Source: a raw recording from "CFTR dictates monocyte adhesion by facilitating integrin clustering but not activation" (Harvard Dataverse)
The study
The authors ask how CFTR, the protein mutated in cystic fibrosis, affects monocyte adhesion and the integrins involved. Monocytes were recorded in flow chambers on three experiment days, with or without the chemokine CCL2 and with 0, 10 or 50 µM CFTR inhibitor.

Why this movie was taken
It is one of several fields with CCL2 and no inhibitor, for comparison with the other conditions. 'Adherence' names the assay, not what each cell does. The monocytes' source is not recorded for this assay. The paper describes a chamber coated with P-selectin and ICAM-1. Greyscale is transmitted light with DIC-like relief; nothing is fluorescent, and integrins cannot be seen. Dark bands at top and bottom appear to be the channel walls. Flow is thought to run right to left. The field is 512 x 512 pixels, about 0.97 µm per pixel (inferred). There are 30 raw frames, 0.1 s apart (inferred rate), covering 0 to 2.9 s, with fixed contrast and no registration or shading correction. Shear stress and time since flow began are unknown; no addition during the movie is recorded. Cell density differs between fields.

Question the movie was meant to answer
How do individual monocytes in this field behave under flow over about 3 s with CCL2 present and no CFTR inhibitor?

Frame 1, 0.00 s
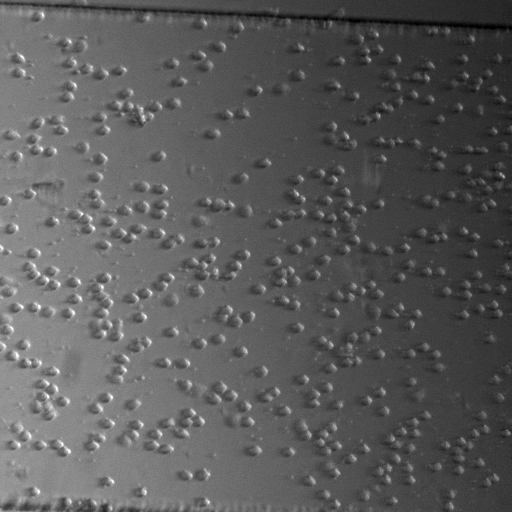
Monocytes are being carried over a surface that stands in for inflamed vessel wall, reportedly coated with P-selectin and ICAM-1. In other work, PSGL-1 on the monocyte makes fast-forming, fast-breaking bonds with P-selectin, so the cell is slowed and rolls. CCL2 acting on CCR2 can then signal through G proteins to switch integrins such as LFA-1 and Mac-1 to higher affinity, and their grip on ICAM-1 stops the cell against the drag of flow. With CCL2 present and CFTR uninhibited, this field is a reference for asking whether CFTR influences that step; over 3 s, a cell's motion is the only readout of its bonds.

Several hundred monocytes already occupy the chamber floor, singly and in short chains or clumps of touching cells. Most are compact and round, about 10–12 µm across, with no obvious flattening or protrusions, so they have not visibly spread, whether they are held, rolling or merely settled. Most are sharp, which places them near one plane, probably the coated surface; a few blurred but still round ones probably sit slightly off it. The chains could reflect cells captured beside bound neighbours, or chance crowding. One frame cannot separate firm arrest from slow rolling.

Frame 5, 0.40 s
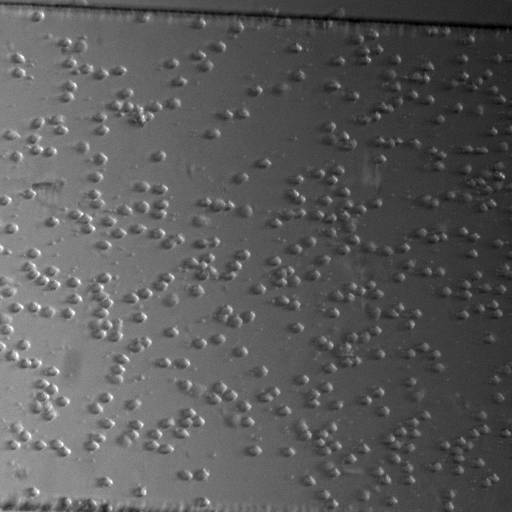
Nearly all the monocytes resist the flow: over 0.4 s, most singles, chains and clumps stay within a small fraction of a cell diameter of where they began. This argues against fast rolling and means their bonds hold against drag for at least this long. It fits integrin-mediated arrest on ICAM-1, but slow rolling, or a pause on P-selectin bonds, could look the same over so short a time. A few cells, such as one beside the lower wall and one at the edge of a clump left of centre, creep about 2 µm downstream, probably slow rolling.

Holding is not universal. In a group left of centre, one monocyte keeps its place beside its neighbours until 0.2 s and is gone by 0.3 s, leaving a faint streak about 100 µm long downstream. Its last bonds probably failed together, and the flow swept it off at roughly 1 mm/s rather than rolling it along. A second cell, in a small cluster right of centre toward the lower wall, leaves differently. It jumps about 25 µm by 0.3 s and smears over a further 20 µm or so by 0.4 s, far slower than the first. Probably brief bonds or contacts keep catching it.

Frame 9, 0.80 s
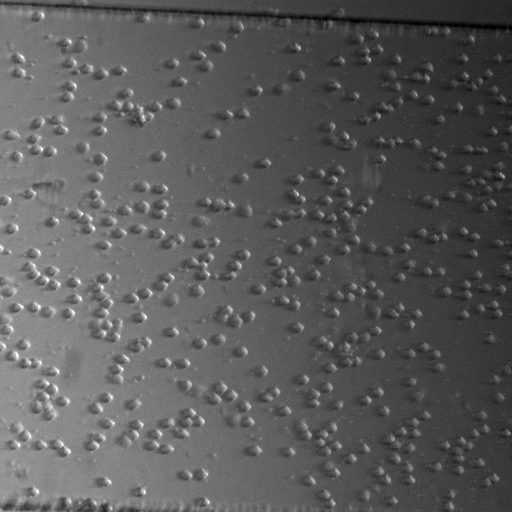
Most monocytes still resist the drag, and singles, chains and clumps now hold essentially the same places across 0.8 s. For these cells sustained rolling at tens of micrometres per second is excluded. Firm, probably integrin-mediated arrest becomes more likely, though very slow rolling would still be hard to see.

Two cells are lost to the flow. One at the edge of a clump left of centre creeps about 4 µm along its neighbours by 0.6 s and is gone at 0.7 s, leaving a faint streak some 170 µm long, so its weakening hold ends in free flow at well over 1 mm/s. The cell that had come loose toward the lower wall lingers against a touching pair at 0.5 s, slips past by 0.6 s, then streaks away at 0.7 s. Its earlier slow progress was therefore probably a series of brief catches that failed to hold.

Another monocyte, at the upstream edge of the crowded group right of centre, advances about 9 µm downstream, fastest at 0.5–0.7 s, while the neighbour ahead of it stays put. That is roughly 20 µm/s, what one expects of a rolling cell whose P-selectin bonds break at the rear as new ones form at the front; sliding on a few weak bonds is possible. A few others, including one by the upper wall, shift about 2 µm, probably creeping. So CCL2 and uninhibited CFTR coexist with mixed grip strengths.

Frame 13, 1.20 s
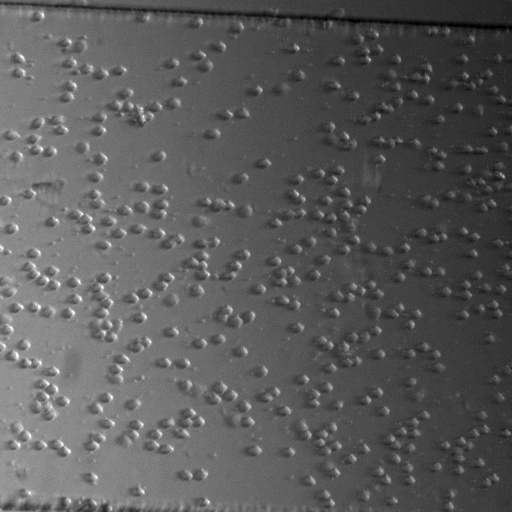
Most monocytes still hold against the drag, extending their near-stationary hold to 1.2 s and strengthening the case for arrest, though integrin engagement is only inferred. A minority keep moving downstream, and unevenly.

Near the lower wall, one monocyte barely moves at first, steps about 8 µm between 0.9 and 1.0 s, then creeps to about 13 µm in total. Its load-bearing bonds probably failed together, and new P-selectin or integrin bonds caught it before the flow could carry it off; release of one cell and capture of another nearby is less likely but possible. A second monocyte farther downstream behaves alike: it holds until about 1.0 s, then covers about 7 µm, some 5 µm of it between 1.1 and 1.2 s. Such pause-and-step motion fits a few bonds sharing the load better than smooth rolling.

Contact does not guarantee arrest: one cell slips about 3 µm along the underside of a clump left of centre, and another advances about 5 µm over its neighbours, mostly after 1.1 s. The earlier roller right of centre slows to about 2 µm over this interval, perhaps through added bonds or obstruction by the cell ahead.

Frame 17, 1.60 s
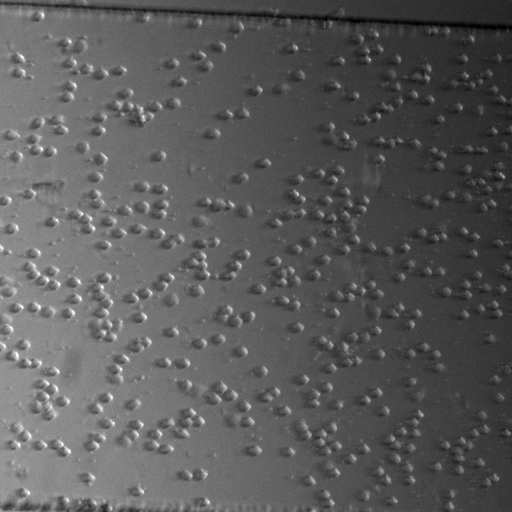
Most monocytes keep their grip, now for 1.6 s, while most of the mobile few move more slowly, and I see no further clear detachment. Near the lower wall, the monocyte that had lurched about 13 µm now creeps only about 3 µm, in small increments. The one farther downstream slows from about 7 to about 2 µm. Both therefore remain tethered at under 10 µm/s. This favours recapture over replacement by a passing cell for the first one. Slowing could mean that more P-selectin bonds have formed, or that integrins are beginning to share the load, but the movie cannot separate these, and neither cell has arrested.

Another monocyte, at the upstream end of a chain in the lower right, advances about 5 µm, mostly within 0.1 s, while its neighbours hold, so the group does not move as a unit. The earlier roller right of centre creeps another 1–2 µm, consistent with continued bond turnover or obstruction ahead. None of the held cells visibly flattens.

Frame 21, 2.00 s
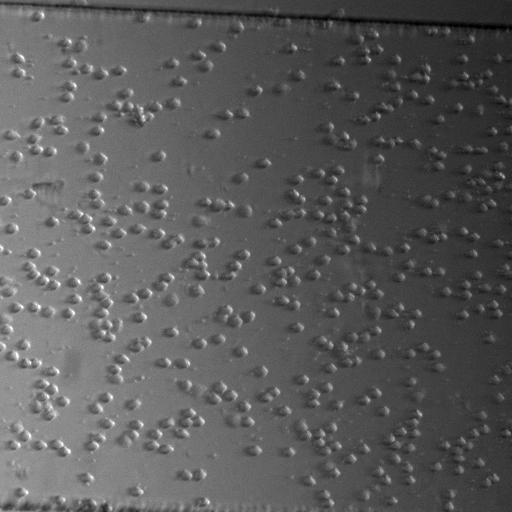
Most monocytes continue to hold against the drag, now for 2.0 s, and I see no clear detachment or new capture. Near the lower wall, the two monocytes that had stepped now edge only 1–2 µm downstream in 0.4 s, roughly 3 µm/s, while one beside the wall covers about 4 µm. Such slow, small advances fit bonds being replaced a few at a time, whether P-selectin bonds alone or with some integrin help. Drag is normally weaker beside a channel's side wall, so slow movement there need not mean stronger adhesion.

Right of centre, the earlier roller has not stalled: it edges about 2 µm in 0.4 s, roughly 4 µm/s, the same slow pace as in the previous interval. Its bonds therefore still turn over, though stronger bonding or contact with the cell ahead may be holding it back. The held cells stay round, so their stability does not depend on visible spreading.

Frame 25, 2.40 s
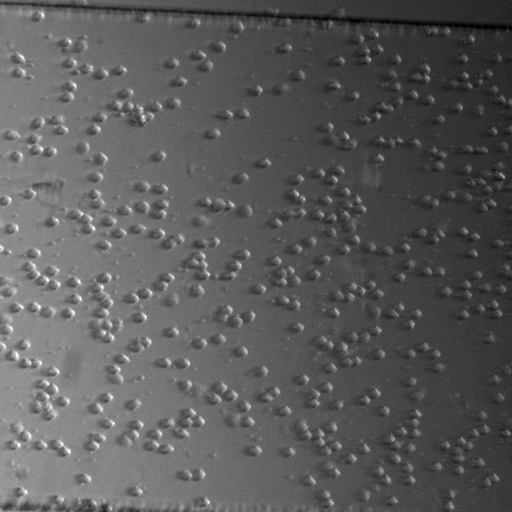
Most monocytes keep their hold, now for 2.4 s, so bonds stable against drag remain the rule; a few contacts still give way abruptly. Near the upper wall, one isolated monocyte advances about 5 µm, mostly between 2.1 and 2.2 s, and remains bound. Probably a few load-bearing bonds failed and others caught it. With no neighbour in contact, this argues against collision as the trigger.

At the upstream edge of the group right of centre, the earlier roller, which had been creeping, steps about 6 µm downstream between 2.0 and 2.2 s. It is smeared by its own motion at 2.1 s, then sharp and nearly still beside its neighbours. Its bonds probably failed and reformed within about 0.2 s, or it was stopped by the cells ahead; the frames cannot say which.

Left of centre, another monocyte slips about 4 µm, while several along the lower wall creep 1–3 µm, fitting continued bond turnover. Neither CCL2 signalling nor integrin state can be read directly from these differences.

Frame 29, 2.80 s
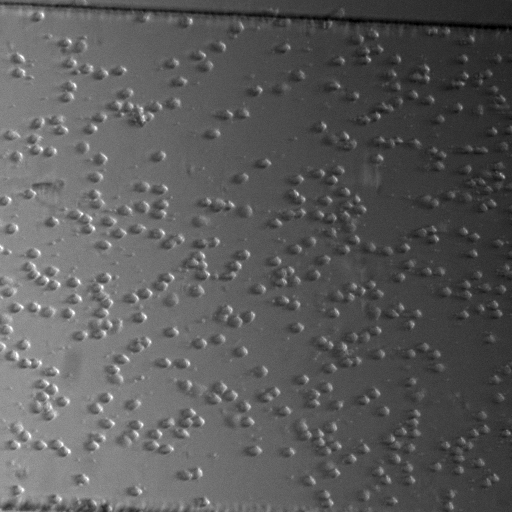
A monocyte at the edge of the clump left of centre loses its grip and is caught again. It is the one that had slipped along the underside of its neighbours. Between 2.5 and 2.6 s it leaves, and a faint track passes under the clump to a blurred body downstream; by 2.7 s a sharp cell rests about 26 µm from where it had been, and it stays put at 2.8 s. The neighbours it uncovered do not move into the gap. Probably its last bonds failed together and new ones caught it within about 0.1 s. P-selectin forms bonds fast enough for such a catch; integrin involvement cannot be judged.

Short steps become frequent elsewhere. A monocyte beside the upper wall advances about 7 µm, mostly between 2.5 and 2.6 s, then creeps on. Three others, two in groups toward the upstream end and one right of centre, each move about 6–7 µm and remain bound. Lower-wall cells still creep 2–3 µm. A small change in flow could contribute to this cluster of steps, but most monocytes remain in place, now for 2.8 s, without visible spreading.

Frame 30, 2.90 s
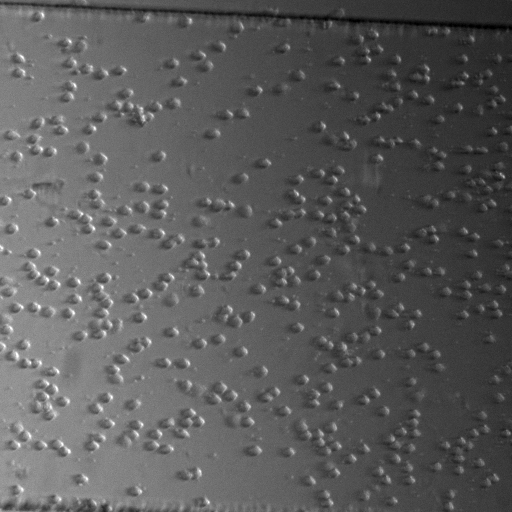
Most monocytes keep their grip to the end, now for 2.9 s; over this last 0.1 s even the creeping cells I could follow advance by no more than about 1 µm. The clear exception is at the upstream end of the field, toward the upper wall. A cell at the very edge of the field, beside a held monocyte, had kept its place until about 2.7 s. At 2.8 s it was gone from there and a smeared body lay below its neighbour; now a sharp, round cell sits just past that neighbour, about 16 µm downstream of the edge. Most simply, the edge cell broke its bonds, slipped round its neighbour and was slowed again by P-selectin bonds or by contact. A newly arriving cell cannot be wholly excluded, because the edge cell lay partly outside the view. With no later frame, arrest cannot be confirmed.

With CCL2 present and CFTR uninhibited, this field therefore shows persistent holding in the majority, with a minority creeping, lurching, detaching or being caught. Firm, integrin-mediated arrest is probable for many held cells, but neither integrin involvement nor any role for CFTR can be established from this field alone.

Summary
Monocytes on a surface reportedly coated with P-selectin and ICAM-1 balance flow drag against adhesive bonds. In other work, P-selectin bonds turn over quickly and support rolling, while CCL2 signalling strengthens integrin grip and stops the cell. Here about nine in ten of some 340 monocytes, single or clustered, hold the same places from 0 to 2.9 s and stay round.

A minority move downstream, mostly in pauses and steps. Three let go early: one left of centre by 0.3 s and one at a clump edge by 0.7 s are swept off at 1 mm/s or more, while one toward the lower wall is lost at 0.7 s after lingering at neighbours. A roller right of centre advances about 9 µm at 0.4–0.8 s, creeps, then steps 6 µm at 2.0–2.2 s. Near the lower wall, one lurches at 0.9–1.0 s, then creeps, covering about 25 µm in all. After 2.1 s two cells near the upper wall step about 4–5 µm within 0.1 s. At 2.5–2.7 s a cell at the edge of a clump lets go and comes to rest about 26 µm downstream, probably recaptured.

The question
The movie answers this partly. About 90% of monocytes hold within about 1 µm over 2.9 s. Roughly 30 creep, step, detach or appear to be caught: detachment by 0.3 and 0.7 s, stepping at 0.9–1.2 s, slowing by 1.6 s and release with probable recapture at 2.5–2.7 s. The count is approximate, since touching cells and debris blur it. Three seconds cannot separate lasting arrest from very slow rolling, and shear and time under flow are unknown. Judged the same way, another CCL2 field holds about 90%, two sparser fields without CCL2 about 60–75% (debris included), and one with 10 µM inhibitor about 99%. This fits a CCL2 effect and shows no loss of holding with inhibitor, but so few fields from one day cannot settle either. Nor can the movie show that integrins hold the cells: in HL-60 cells, PSGL-1 ligation alone can activate β2 integrins (PMC3849276). Integrin blockade is needed.

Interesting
First, monocytes that barely move can suddenly step several micrometres and hold again, even without a touching neighbour (lower wall, 0.9–1.0 s; upper wall, after 2.1 s). A few bonds may carry most of the load. The stepping is clear, the cause a guess, and small flow changes may add to it. Faster imaging at set shear, with P-selectin or integrin blockade, would test it.

Second, touching monocytes do not share one fate: edge cells slip or leave while neighbours hold, and the roller right of centre slows on nearing others. Some that let go are gone within 0.1 s, others are caught nearby. Clumps may block or shelter cells, and leukocyte contacts may help recapture. I am fairly sure of the independent movement, less sure what does the catching. Tracking at several densities, with PSGL-1 or L-selectin blockade, would help.

Third, monocytes resist drag without visible spreading. Holding may precede spreading, or not need it; the round shape is clear, but small contacts are invisible. Longer recording with interference reflection microscopy, which shows close contacts, would test this.

